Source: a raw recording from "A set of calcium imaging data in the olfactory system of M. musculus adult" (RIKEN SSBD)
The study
The authors use two-photon GCaMP imaging in living adult mice to compare activity at several levels of the olfactory system during nasal airflow (natural breathing, artificial sniffing or continuous flow) and during odors at several dilutions.

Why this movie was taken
It is one trial of many in a guaiacol/acetophenone series with periodic or continuous airflow; it was not picked for what it shows and may be uneventful. From the file label, the odor is acetophenone 1:100 with continuous airflow instead of sniff pulses; the odor itself may be pulsed. The signal is inferred to come from mitral/tufted cell dendrites in glomeruli of the olfactory bulb. Both panels show the same 509 x 24 µm strip (0.66 µm per pixel). Top: GCaMP fluorescence (gray). Bottom: dF/F against the mean of 47-52 s: black no change, red to yellow to white increase, blue to cyan decrease. Frames are 0.106 s apart, each the mean of 3 scans, covering 47.0-68.8 s of a 76 s recording. Stimulus times are not recorded; odor onset at about 54 s is inferred from other trials in the series. The dF/F is blurred; motion and bleaching are not corrected, and no breathing trace is available.

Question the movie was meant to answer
Does fluorescence in this strip change around the odor under continuous airflow, and if so where, when and in which direction?

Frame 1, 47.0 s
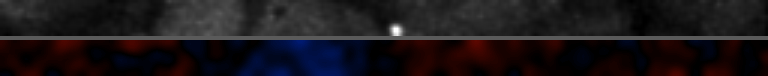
The strip crosses a row of olfactory bulb glomeruli, where the axons of sensory neurons sharing one odorant receptor converge on the apical dendrites of mitral and tufted cells. Odorant binding in the nose makes those axons release glutamate; the dendrites depolarise, calcium enters, and GCaMP brightens. Periglomerular and short-axon cells inhibit the same circuit, so a glomerulus can also fall below its resting level. Sensory neurons also respond to airflow itself in other work, and inhalation normally packages their input into bursts. Continuous flow should remove that air rhythm, although the odor itself may be pulsed, so this trial asks what acetophenone evokes without sniff pulses.

Two neighbouring patches of brighter neuropil, roughly 60 and 85 µm across and separated by a darker gap, are probably individual glomeruli; the median effective diameter in adult mice is about 78 µm [PMC12686850]. The compact, very bright spot beside the second could be a strongly labelled cell body or an autofluorescent deposit.

The bulb is presumably in its pre-odor state, about 7 s before the inferred onset. The second glomerulus sits about 10% below its own 47–52 s average while tissue to either side is near or slightly above. That local dip could be ongoing activity at a low point, although one frame cannot separate this from noise, slight movement or focus drift.

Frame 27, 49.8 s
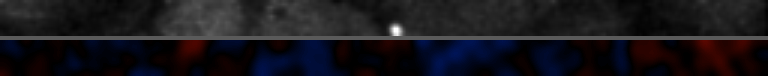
The two glomeruli are fluctuating around their resting level before the inferred odor onset, with no lasting change. Within about 0.4 s the second glomerulus goes from its dip to above average and the first brightens with it. The rise stops near the glomerular borders, while the tissue beyond the bright spot stays near or below average. By 48.0–48.4 s the first glomerulus has fallen below its mean. The second rises weakly again near 49.3 s and is slightly low by 49.8 s.

A brief shared rise is probably a small burst of mitral/tufted dendritic calcium, driven by spontaneous receptor-neuron input or residual breathing and airflow. The later mismatch suggests partly independent input or local inhibition, but those swings are close to the flicker elsewhere. The bright spot stays in place, which argues against sideways motion, though focus shifts remain possible. Without a breathing trace, no respiratory rhythm can be assigned. Any odor response must outlast or exceed these fluctuations.

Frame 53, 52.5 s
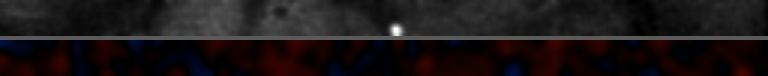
The first glomerulus is probably still bursting spontaneously before the inferred odor onset. Its neuropil drops to about 20% below its mean across its full width at 50.7–50.8 s, rises above it from 51.0 to 51.4 s, is low again at 51.9–52.1 s, bursts briefly to about 30% above at 52.3 s, the largest excursion so far, and is back at baseline by 52.5 s. The swings stop at its borders, as expected if one receptor's axons drive a shared mitral/tufted dendritic tuft. The dips need not be inhibition: a mean that includes bursts lies above the quiet level between them.

The tissue beyond the bright spot swings weakly the opposite way, up at 50.7 s and down at 51.1 s, while the second glomerulus follows its own course. That argues against a uniform focus or laser change, though uneven motion remains possible. Earlier I treated this tissue as surround; its faint, bounded patches probably include one or more dimmer glomeruli. The bursts come irregularly, with no steady rhythm, and nothing sustained has begun.

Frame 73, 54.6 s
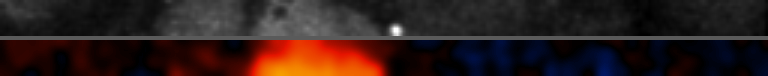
The second glomerulus has begun a strong response, probably to acetophenone arriving in the nose. Its dendritic calcium hovers around baseline and dips slightly at 53.9 s. It is barely above baseline at 54.3 s, then climbs steeply by 54.6 s, far beyond any earlier fluctuation. The rise fills the neuropil almost to its curved edge, about 85 µm across. That suggests synchronous glutamate release from one receptor's axons onto many mitral/tufted tufts, with dendritic excitation spreading it further.

The first glomerulus, just across the dark gap, shows only weak, patchy increases. Its receptor is probably less sensitive to this odor, or its response is slower or suppressed. The bright spot stays put, so movement is an unlikely cause. The tissue beyond it is weakly low, but was already so by 53.2 s, so this is not evidence of lateral inhibition triggered by the response.

The timing fits the inferred 54 s onset; without a stimulus record, a large spontaneous or breath-driven burst remains possible until its duration is seen.

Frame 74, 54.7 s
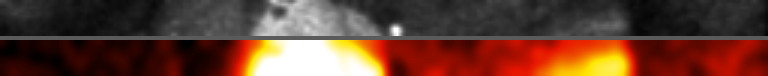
Acetophenone has probably now recruited a second odor channel. The dim patch beyond the bright spot goes from slightly below baseline to a strong calcium rise within about 0.1 s. This supports the earlier guess that it is a third glomerulus, since its neuropil brightens in the raw signal too and the rise stops sharply at its far border. It follows the second glomerulus by roughly one frame. A less sensitive receptor or later odor arrival at its sensory neurons could explain that lag, as could slower buildup of mitral/tufted dendritic excitation.

The second glomerulus is still climbing and now saturates the dF/F scale, so its peak cannot be read there. The first stays near baseline, which makes this a selective response rather than a general brightening. Tissue around the third glomerulus also rises weakly, including beyond its border, from out-of-focus fluorescence or diffuse dendritic activity. Its earlier low signal has gone, so no lasting surround inhibition is visible.

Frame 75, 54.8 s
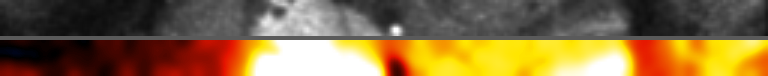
Acetophenone is probably now recruiting much of this side of the strip. Within about 0.1 s, dendritic calcium rises strongly between the bright spot and the third glomerulus, and again in neuropil past that glomerulus's far border. The third glomerulus itself reaches the top of the dF/F scale. Raw fluorescence rises in these areas too, and the darker gap beyond the third glomerulus rises less, so I was probably wrong to suggest that the weak rise there was mainly out-of-focus light. The new areas may be further glomeruli, whose receptors reach threshold as odor builds up in the nose; dendrites or short-axon cells could also spread excitation between glomeruli.

The first glomerulus still shows only a weak rise, strongest beside the second, where blur could contribute. This one-sided pattern argues against a global laser or gain change. The bright spot has little relative change, consistent with a deposit or an unresponsive cell. The second glomerulus remains saturated, hiding its peak, and no inhibition is visible.

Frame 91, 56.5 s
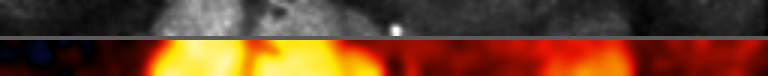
The first glomerulus has now joined the response late: its dendritic calcium jumps across its full width between 54.8 and 55.1 s and stays raised, reaching half of its first peak about 0.3 s after the second did. Slower receptor-neuron recruitment, slower dendritic excitation or early inhibition could each delay it. The second glomerulus stays strongly active, but each successive peak is lower, at 55.4, 56.0 and just after 56.5 s. Nearly two seconds of elevated calcium make a brief spontaneous burst unlikely.

The response is also rhythmic, with a period of about 0.6 s. The tissue beyond the bright spot falls at 55.3, 55.9 and 56.5 s and rebounds at 55.6 and 56.2 s, the third glomerulus swinging with it from a higher level. The second peaks just before them, and the first dips as they peak. No such rhythm preceded the response, and a repeat trial shows the same one at the same delay after odor onset, so the odor is probably delivered in pulses through the continuous air; free breathing would not keep step with the stimulus. Mitral and tufted cells can follow odor pulses at 2 Hz and far faster [PMC9145232]. Abrupt steps in timing at glomerular borders argue against motion as the cause.

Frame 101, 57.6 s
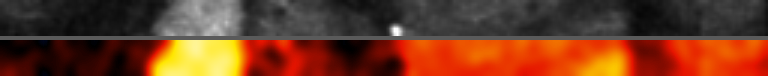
The response has become a repeating wave in which the glomeruli take turns. The second glomerulus peaks at 56.6 s, falls steeply by 57.1 s, is strong again at 57.3 s and is weak, though still above baseline, at 57.6 s. The third and the tissue beyond the bright spot peak near 56.7–56.8 s and again at 57.4 s, trailing it by roughly 0.1 s; the first peaks about 0.25 s after that tissue, so it dips as they peak and recovers as they fall. Earlier I described the first and the others as alternating; a fixed delay after each pulse explains it as well as mutual inhibition would.

The cycle holds at 0.6 s, the interval of the artificial sniffs in sister trials, although the airflow here is continuous. That regularity suits odor pulses from the delivery system better than breathing. In other work, glomeruli activated by the same odorant differ in onset latency and duration already at the glutamate input [PMC8059884], so receptor-neuron timing could set much of the order. Falls from strong to weak within 0.2–0.3 s suggest that input stops abruptly between pulses, perhaps helped by periglomerular inhibition.

The processes at the outer edge, beyond the first glomerulus, dip slightly at 56.6–56.8 and 57.3–57.5 s, consistent with inhibition.

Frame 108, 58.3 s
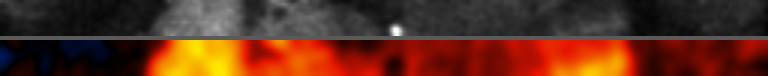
The glomeruli complete another turn of the repeating wave. Dendritic calcium in the second glomerulus climbs from 57.6 s, peaks at 57.8 s, returns to about baseline by 58.2 s and is rising again at 58.3 s. The tissue beyond the bright spot peaks at 58.0 s, as the first glomerulus dips. The first recovers by 58.2 s and never returns to baseline, so it probably receives more prolonged input or clears calcium more slowly. The cycle again lasts 0.6 s, with the second's peaks shrinking steadily while those beyond the bright spot now hold their height. The pulses therefore still reach the nose, and the second is adapting to them or being increasingly restrained.

The third glomerulus rises ahead of the tissue beside it, at 57.8 s and again at 58.3 s, which supports separate input. The processes outside the first are weakly below baseline as the others peak, possibly through inhibition.

The second's calcium falls by half in roughly 0.2 s after its peak, which a fast GCaMP can follow once input stops. The bright spot and borders hold still, so focus shifts need not be invoked.

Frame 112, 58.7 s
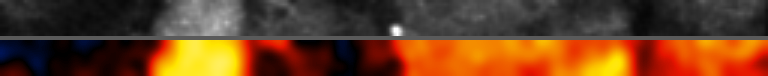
The glomeruli fire through one more cycle in the same staggered order. Dendritic calcium in the second glomerulus peaks at 58.4 s, about 0.6 s after its last peak. The third reaches the top of the scale at 58.5 s, the tissue between it and the bright spot stays high through 58.5–58.6 s, and neuropil past the third's far border peaks at 58.6 s. By 58.7 s the second is near baseline, slightly below beside the bright spot. The first, lowest but still active at 58.5 s, is strong again.

The timing is uniform inside each glomerulus and steps at its border, which neither a focus shift nor sliding tissue would produce, so this order is neural. Each receptor channel probably gets odor-pulse input at its own fixed delay, with local inhibition perhaps sharpening the falls.

The second's peaks have dropped by a roughly equal step with every pulse since 54.9 s, to about a third of the first, while the third's still saturate. Receptor-neuron adaptation or growing inhibition must be weakening the second selectively. In other mice, repeated odor lowered mitral/tufted output more than receptor-axon input [PMC8474650], so the bulb itself could contribute.

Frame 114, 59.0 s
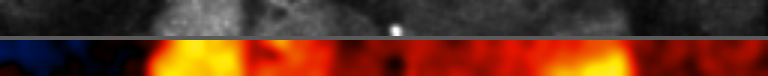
The glomeruli pass through the quiet phase of one cycle and begin the next. At 58.9 s, dendritic calcium in the second glomerulus is at its pre-odor mean in the centre and slightly below it beside the bright spot, and the tissue beyond the spot and the third glomerulus also drop. By 59.0 s the second is rising again, about 0.6 s after its previous rise began, so the next odor pulse has probably arrived. The dip may reflect inhibition after the burst, but the reference mean includes spontaneous activity.

The third rebounds in the same frame, while tissue on both its sides stays low or falls further. This is the clearest evidence yet that its mitral/tufted tufts receive separate input. The first stays strongly active, highest while the others are low, and eases slightly as the second returns, as its fixed delay predicts.

The processes outside the first remain weakly below baseline. They dip with each cycle, and in a repeat trial the same odor also lowers them, so weak inhibition or loss of ongoing input fits better than bleaching or drift.

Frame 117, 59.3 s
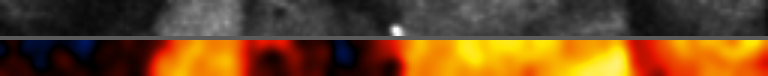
The glomeruli run through another staggered cycle, and the second's burst has shrunk again. Its dendritic calcium peaks at about 59.1 s, well below its 58.4 s peak and about a fifth of its first, and is near baseline by 59.3 s, slightly below it beside the bright spot. The tissue beyond that spot and the third glomerulus still peak strongly at 59.2 s, keeping the 0.6 s cycle. Since the second has weakened with every pulse while its neighbours hold steady, this is selective decline, probably through receptor-neuron adaptation or growing inhibition; bleaching or a general fall in odor should weaken the others too.

The neuropil past the third joins at 59.2 s and stays high at 59.3 s as the third eases, so it again trails slightly, perhaps through slower recruitment. The first is lowest at 59.2 s, while the others peak, and is already recovering at 59.3 s.

The processes outside the first move patchily back toward baseline at 59.3 s, repeating their dip as the far side peaks and their return as it falls.

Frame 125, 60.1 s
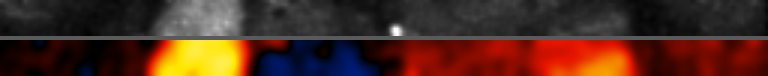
The glomeruli complete another cycle, but the second is now held mostly near or below rest. Its dendritic calcium falls below the pre-odor mean across most of its width at 59.4 s, recovers to only a weak peak at 59.7 s, then drops lower at 60.0 s. Suppression is therefore building under the shrinking bursts while odor pulses still arrive, through receptor-neuron adaptation or growing inhibition. The third glomerulus and neighbouring tissue still peak strongly by 59.7–59.8 s. The third leads, already rising at 59.6 s and again at 60.1 s while tissue beside it stays low, which favours separate input.

Between 59.8 and 60.0 s the first climbs from its lowest level in this cycle to its highest as all the others fall. This is the delayed response it makes after every pulse, about 0.25 s behind the tissue beyond the spot, and a rise of this speed is ordinary for GCaMP when input is synchronous.

The processes outside the first are low at 59.6–59.8 s and recover by 60.0 s, so they too vary with the odor cycle.

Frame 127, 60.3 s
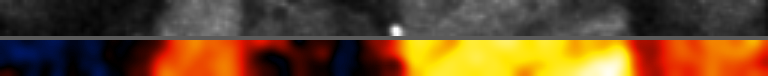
The glomeruli on the far side of the bright spot start another burst, while the second now barely responds. Dendritic calcium in the third glomerulus leads from the part near its far border, already raised at 60.1 s and close to the top of the scale by 60.3 s. The tissue between it and the bright spot climbs steadily to a strong level, and the neuropil past the third jumps only at 60.3 s. That order again suggests different input delays.

The second rises from about 20% below rest at 60.0 s to only about 10% above it. After its steadily shrinking bursts, the last at 59.1 and 59.7 s, its excitation is almost cancelled. Because its neighbours remain strong, channel-specific adaptation or inhibition is more likely than the odor running out.

The first eases in steps over 0.2 s, as its response to the previous pulse decays. The processes outside it slip below baseline as the others rise, repeating their dip; inhibition by the active glomeruli could cause this, though loss of ongoing input remains possible.

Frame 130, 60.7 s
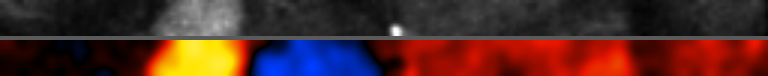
The second glomerulus has gone from a vanishing response to clear suppression. After a last rise to about 10% above rest at 60.2–60.3 s, its dendritic calcium falls below baseline by 60.4 s and sinks steadily to about a third below the pre-odor mean by 60.7 s, filling the same curved outline its earlier bursts filled. Troughs below rest began about a second earlier, so this deepens a process already under way, and failing excitation is no longer the whole story. Periglomerular or short-axon inhibition is possible, but adapted receptor neurons could also remove the ongoing input included in its reference mean; in other work, suppressed mitral/tufted calcium nearly always came with suppressed glutamate input [PMC8059884].

The third glomerulus and the tissue toward the bright spot stay strong until 60.4 s, then fall together but remain above baseline. Neuropil past the third peaks at 60.4 s, slightly late again. The first builds to a strong level as they fall, its usual delayed response. The processes outside the first return toward baseline, keeping their place in the cycle.

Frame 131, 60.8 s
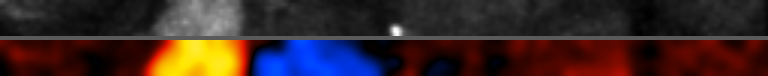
The glomeruli beyond the bright spot are probably losing their odor drive while the second stays suppressed. Dendritic calcium between the bright spot and the third glomerulus drops from moderately raised to near its pre-odor mean within 0.1 s, lower than in any earlier trough, at a moment when the third should already be rising with the next pulse. The third and the neuropil past it also fall but stay weakly active, so their input may end later or their calcium may clear more slowly. A missing odor pulse would explain this better than another quiet phase of the cycle.

The second sinks only slightly further as its neighbours fall, so its suppression does not simply track their activity from moment to moment. Lasting inhibition or loss of ongoing input would fit.

The first stays strongly active, still in its delayed response to the last pulse, and the tissue and processes outside it rise slightly above baseline as the far side quiets. The fall is no faster than those after earlier pulses, so it needs no focus shift.

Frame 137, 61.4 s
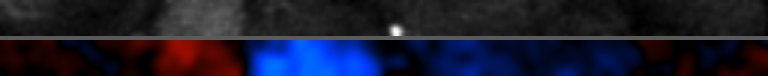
The odor-driven wave is shutting down across the strip, probably because the odor pulses have stopped after ten. The third glomerulus and tissue toward the bright spot should have burst again by about 61.0 s. Instead they slip weakly below their pre-odor mean and stay there. The first glomerulus fades within unchanged borders, slowly until 61.2 s and then faster, and is only weakly active by 61.4 s. Its earlier dips were followed by recovery; now it falls without returning, so it outlasts the others by about 0.6 s, as a slower or more prolonged receptor-neuron input would. The faster end suggests late loss of drive or inhibition beyond simple GCaMP decay.

The second stays deeply suppressed at about half its pre-odor fluorescence, without rebounding as its neighbours quiet. Lasting inhibition or lost ongoing input still fits.

Thin processes at the strip's outer edge, beyond the first, brighten by about half at 60.9 s and fade by 61.2 s. They were slightly depressed through the odor cycles, and two other acetophenone trials also show a rise, of varying size, just after the odor response ends. This is probably an offset or rebound response of dendrites in a glomerulus that acetophenone weakly inhibits; guaiacol, in sister trials, excites that region strongly.

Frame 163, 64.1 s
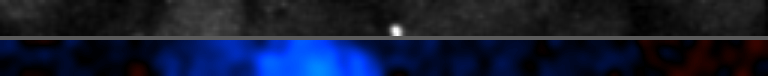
The odor-driven wave has ended, and what remains is a lasting undershoot. The first glomerulus drops from weakly active to just below its pre-odor mean by 61.8 s and is clearly low at 62.3–62.9 s. It partly recovers near 63.2 s, then falls back to about 20% below. The third glomerulus and its neighbours show no burst over more than four cycles' worth of time, so the pulsed drive has stopped. The swings have vanished with the odor while the mouse presumably kept breathing, so neither breath-paced input nor breathing-linked movement made the earlier rhythm.

The second stays deeply suppressed, at about half its pre-odor fluorescence within its curved border, over 3 s after the low began, easing only slightly around 63.2–63.7 s. Its suppression outlasts its neighbours' bursts, so it does not need their ongoing activity. Slow inhibition or adapted receptor neurons that have lost spontaneous input are likely causes; the second, which responded most strongly to acetophenone at first, is also the most suppressed of the fully traced glomeruli. Neuropil beyond the third stays near or slightly above baseline, which argues against uniform bleaching.

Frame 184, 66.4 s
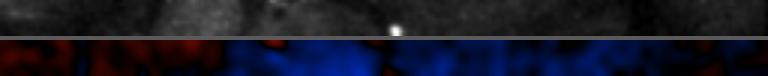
The second glomerulus is slowly coming out of its suppression. Its dendritic calcium eases from about half its pre-odor level at 64.1 s to roughly 20% below it by 66.4 s, still within the same curved border. Bleaching would not reverse, so a recovering physiological state is more likely: receptor neurons regaining spontaneous release after adaptation, or slow inhibition fading. A recovery lasting seconds fits either.

The first glomerulus climbs unevenly out of its shallower undershoot. It is about 30% low across its width at 64.6 s, near baseline by 65.2 s, dips weakly again and reaches baseline at 66.4 s, so small spontaneous bursts are probably returning. Tissue beyond the bright spot tends to move the opposite way, slightly up at 64.7 and 66.0 s and low at 66.4 s, as before odor, but these swings are barely above the flicker. Tissue outside the first rises with it at 66.4 s, so uneven focus shift may contribute.

The third stays weakly low without bursting, so the odor response has not resumed.

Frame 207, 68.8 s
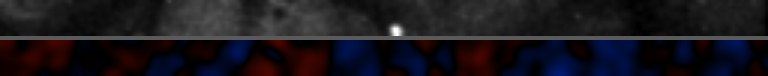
The second glomerulus has largely emerged from suppression and again fluctuates around rest. Its dendritic calcium reaches about baseline, partly above, by 67.2 s, falls across its width at 67.5–67.6 s, and is patchily near or above baseline at 68.4–68.8 s. This return supports reversible inhibition or receptor-neuron adaptation over bleaching; the swings probably reflect returning spontaneous input, though focus shifts remain possible. The first also dips clearly at 67.5 s, then recovers towards baseline. The third stays mostly weakly low without a burst, so the odor response has not resumed.

The thin processes beyond the first brighten by about a third at 67.4 s and more strongly, by about 60%, at 68.4 s, and are nearly back by 68.8 s, with a weaker rise reaching the first's border. Unlike their flash near 61 s, which followed the end of the odor response, these come at no fixed time after odor, and the same region shows scattered rises at other times in sister trials. They are probably spontaneous calcium events in dendrites of an odor-responsive glomerulus at this edge. Their raw outline also sharpens, as it does when guaiacol excites them, so real dendritic activity is likelier than a focus shift; nothing comparable occurs elsewhere in the strip.

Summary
Odorant receptor axons excite mitral/tufted dendrites within glomeruli, while local interneurons can restrain them. Here the glomeruli fluctuated weakly and irregularly until about 54.3 s. Dendritic calcium then surged in the second glomerulus (54.6 s), the third (54.7 s), neighbouring neuropil (54.8 s) and finally the first (by 55.1 s), as acetophenone probably reached receptors with different sensitivities or kinetics.

The activity became ten waves repeating every 0.60 s. The second led, the third, the tissue beside it and the neuropil past it followed within about 0.2 s, and the first came about 0.25 s after the tissue beyond the bright spot, so it dipped as the others peaked. The rhythm is absent before and after odor and recurs at the same delay after onset in a repeat trial, so pulsed odor delivery, not breathing, probably paced it. The second's peaks shrank with every pulse from the start; its troughs fell below rest from 59.4 s and lasting suppression followed the last pulse, while the others kept responding. The far side stopped after 60.8 s and the first returned to baseline by about 61.6 s. The second recovered slowly, reaching about baseline by 67.2 s. Adaptation, inhibition or both could explain this.

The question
Yes, fluorescence clearly changes around the inferred odor onset. Large increases start at 54.6–54.8 s in the second and third glomeruli and adjoining neuropil, and by 55.1 s in the first. They persist as cycles until about 60.8 s, and to 61.5 s in the first. The main decrease is in the second glomerulus, to about half its pre-odor level from 61 to 64 s and nearly gone by 67 s; the first undershoots by about 20% from 62 to 65 s, and the third by 15–20% to the end. The processes outside the first are weakly depressed during the odor and brighten briefly at 60.9 s. A repeat trial reproduces the order, the rhythm, the second's decline and its suppression, and guaiacol excites a different set of glomeruli, so the pattern depends on the odor and is not a general effect of airflow or movement. Stimulus times and a no-odor trial are still missing, so odor offset and pulse timing are inferred.

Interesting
1. The second glomerulus responds first, loses an almost equal step of its peak with each pulse, then falls to half its resting fluorescence while its neighbours' responses hold. I am confident of this, since the repeat trial shows it too, but not of its cause. Suppressed mitral/tufted calcium usually came with suppressed glutamate input in other work [PMC8059884], favouring receptor-neuron adaptation, whereas repeated odor can reduce bulb output more than its input [PMC8474650]. Imaging receptor axons alongside dendrites, with and without GABA receptor blockers, would separate them.

2. Glomeruli follow each pulse at their own fixed delays under continuous airflow, spread over more than half a cycle. Timing is uniform within each border and steps between them, so I am confident that it is neural; whether receptor kinetics or inhibition sets the delays is open. Varying the pulse interval would help: a fixed delay should stay constant in seconds, while alternation by mutual inhibition should scale with the cycle.

3. Processes beyond the first glomerulus, in a region that guaiacol excites strongly, are weakly depressed by acetophenone and flash as it ends. Two other acetophenone trials also show a rise then, though of varying size, so an offset or rebound response is likely; the flash at 68.4 s looks spontaneous. Confidence is moderate. Averaging repeated trials, and varying odor duration to see whether the flash moves with the offset, would test it.

